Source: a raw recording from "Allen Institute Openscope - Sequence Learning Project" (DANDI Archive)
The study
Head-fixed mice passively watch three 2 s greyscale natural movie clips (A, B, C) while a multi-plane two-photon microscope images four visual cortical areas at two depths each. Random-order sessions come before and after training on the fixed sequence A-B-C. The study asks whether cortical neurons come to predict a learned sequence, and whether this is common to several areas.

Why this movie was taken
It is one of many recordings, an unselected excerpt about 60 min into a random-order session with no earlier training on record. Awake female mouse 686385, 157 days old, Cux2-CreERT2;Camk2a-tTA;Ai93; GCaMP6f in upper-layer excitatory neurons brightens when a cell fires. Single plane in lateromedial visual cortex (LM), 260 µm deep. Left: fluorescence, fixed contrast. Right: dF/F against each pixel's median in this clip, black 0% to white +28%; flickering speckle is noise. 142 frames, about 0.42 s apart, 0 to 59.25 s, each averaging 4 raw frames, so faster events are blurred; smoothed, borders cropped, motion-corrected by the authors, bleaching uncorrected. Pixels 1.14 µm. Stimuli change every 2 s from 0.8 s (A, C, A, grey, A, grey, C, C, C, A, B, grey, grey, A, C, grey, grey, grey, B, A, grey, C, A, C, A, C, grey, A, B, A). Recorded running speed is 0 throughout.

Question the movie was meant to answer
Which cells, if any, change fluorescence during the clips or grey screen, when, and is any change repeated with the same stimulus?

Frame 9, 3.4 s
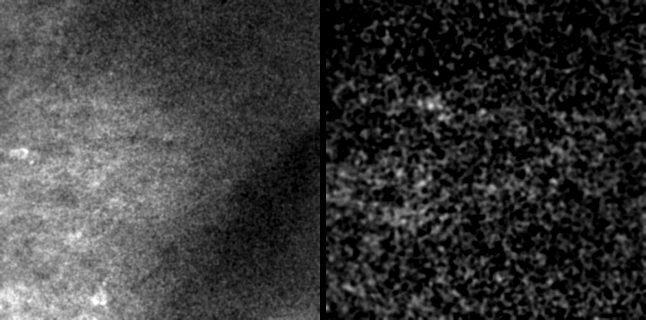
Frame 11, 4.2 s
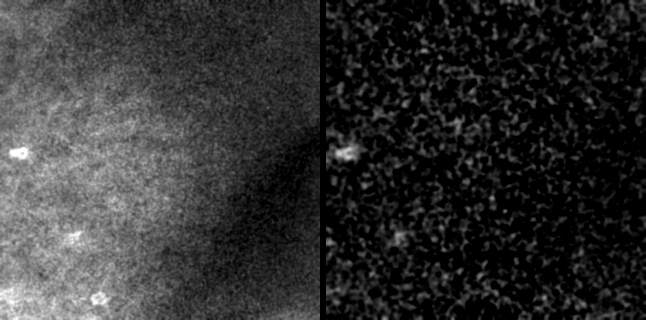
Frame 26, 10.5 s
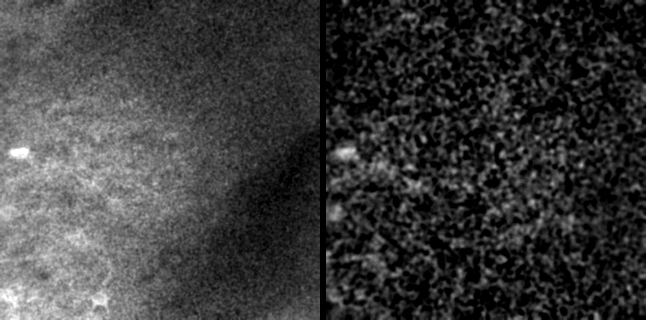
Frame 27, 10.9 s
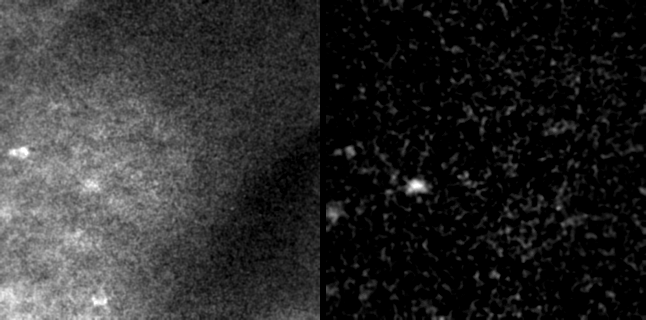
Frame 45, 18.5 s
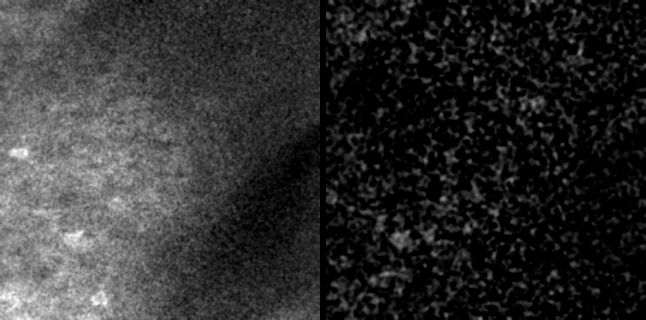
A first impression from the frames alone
Early-C neuropil rise and mid-C firing of the bright-pair neuron succeed or fail together. The notes list these as two separate unreliable candidates, but they occur in the same clips. In the C clips starting at 2.8, 28.8, 42.8 and 50.8 s, neuropil rises at 0.5 to 0.9 s and the pair follows at 1.0 to 1.4 s. In those starting at 12.8, 14.8, 16.8 and 46.8 s, neither clearly happens: four joint successes, four joint failures and no mixed case. The order neuropil then pair is kept within each success. Inference: a gate such as arousal, gaze or cortical state may set whether the clip reaches this patch, so averaging over trials would hide a real response. Alternatively, shared fluctuations unrelated to C produced both. The phases were chosen after viewing and eight trials are few.

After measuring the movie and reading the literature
Patch and neuron answer a clip together
In one minute of recording from a resting mouse, a patch of visual cortex brightened early in a movie clip on four of eight showings and one neuron fired later on those same four, but with eight showings and 23 active spots to choose from, the match between patch and neuron could still be chance.

The coupling between patch and neuron does not pass the strictest test available: allowing for the choice among 23 active regions, p is 0.15, and it was absent in the one other movie with this cell. The tests that would decide it (the whole session, pupil, gaze, simultaneous planes) cannot be run on these files.

What was reported is nevertheless in the pixels. In the C clips at 2.8, 28.8, 42.8 and 50.8 s neuropil rises 2.5-3.7% and the neuron then rises 7-21%. In those at 12.8, 14.8, 16.8 and 46.8 s neuropil stays at or below +0.5% and the neuron at or below +4.6%. All 8 of 8 clips agree, or 7 of 8 with a looser threshold, since 16.8 s is borderline. The correlation is 0.87, permutation p 0.002, and survives local subtraction and detrending. The 'pair' looks like one ring-shaped neuron.

The best-supported part is the neuropil. The rise is confined mainly to the lower left. With the global mean removed, the same patch is found by leave-one-out in three of four successes (z about 3); 42.8 s is weak at 0.5. The maps repeat beyond a shift null that repeats the selection (p=0.007), and three strong-neuropil windows in A or B lack the pattern. This looks like a real visual response to early C that is sometimes missing.

The link to the neuron is suggestive in C and weak elsewhere: patch-neuron r is 0.82 in C, 0.11 in A, 0.12 in grey and -0.28 in B, though B has only three clips. Seven of the neuron's eleven events fall outside C, without a significant neuropil lead, and one B clip is a joint success without the patch.

The gate is untested. Neuropil in the 2 s before the clip predicts the neuron (r 0.76), but shorter windows do not do so significantly (0.62, 0.52), and the early link remains after accounting for it. Three failures are consecutive C clips in one low epoch. The correlation has no direction, as early neuron versus late neuropil gives 0.91. Averaging does not hide the response: the mean still reaches +6.5%.

Ten days later the neuron is almost silent and the link absent (r -0.18). Regions in six movies show no general coupling.

The record reports none of this and no paper was found. Shared variability between neuropil and cells is established in V1, as are shared gain, additive ongoing activity and gain-variable movie responses. This is at most one more example, in LM; chance after selection is the main rival at about 30%.

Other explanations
1. Chance match after selecting cell, windows and clip (about 30%). For: family-wise p=0.15, and 43% of shifted data reach r>=0.87 when cells and phases are both scanned; n=8; no repeat. Against: the reader picked the field's most conspicuous cell, not the best of a scan (the fixed-window raw r of 0.87 has p=0.015, but that compares a raw value with a subtracted null, so it is generous).
2. Slow or global fluctuation unrelated to C (about 12%). For: neuropil follows the dim corners (r about 0.8) and is low from 7 to 18 s; pre-clip level predicts the response; B36.8 is joint without the patch. Against: detrending and global removal leave the link in C.
3. Repetition suppression (about 5%). For: 14.8 and 16.8 s directly follow C; 46.8 s comes 2 s after a C. Against: 12.8 s fails after 8 s without C; 2.8 and 50.8 s succeed 2 s after a C.
4. Contamination of the soma by neuropil, the cell's own dendrites, or motion (about 3%). Against: local subtraction, exclusion of the cell's surroundings, shifts of 0.5 px or less.

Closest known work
Nearest: PMC5519560 (passages opened). Two-photon V1 neuropil in mice: neuropil responses more reliable than cells, neuropil noise correlations coherent to at least 200 µm, neuropil-to-cell noise correlations larger than cell-to-cell and state dependent. Same: neuropil and cells co-vary over repeats. Differs: V1 and gratings. Left as new: only an example in LM with a natural clip, where the neuropil response itself comes and goes.
PMC4534383 (passages opened): shared variability as gain plus offset in anesthetized cats and quietly awake mice. Same: a shared factor scales responses. Differs: spikes, V1, gratings and plaids.
PMC6510533 (passages opened): ongoing activity adds to evoked responses and explains up to 60% of trial variance. Same: ongoing level shifts the response. Differs: widefield, task, no single cells.
PMC8397750 (passages opened): V1 natural-movie responses are time-precise episodes with gain that varies across trials and weeks. Same: phase-precise, gain-variable responses. Differs: no neuropil predictor.
PMC8853659 and PMC12614811 (abstracts listed only): arousal or cortical state and population activity; not opened.

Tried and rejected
First neuropil mask too small (905 px; 162 px local), rebuilt. First event list kept only five events, redone at a lower threshold. Motion as cause: shifts 0.5 px or less, no correlation. Global brightness as sole cause: patch minus global keeps r=0.82. Slow drift as sole cause: detrending keeps r 0.74-0.85. Neuropil lead over this cell outside C: not found. General coupling in six movies: not found. Repeat in training: not found. Significance after choosing among 23 regions: not reached. Averaging and display: each frame averages 4 raw frames, which blurs order within 0.42 s but cannot create a match across clips; the per-pixel median baseline and gamma are fixed; clipping at white hides the tops of large events. The one-minute excerpt limits the test to eight clips and could by itself have given a lucky match.

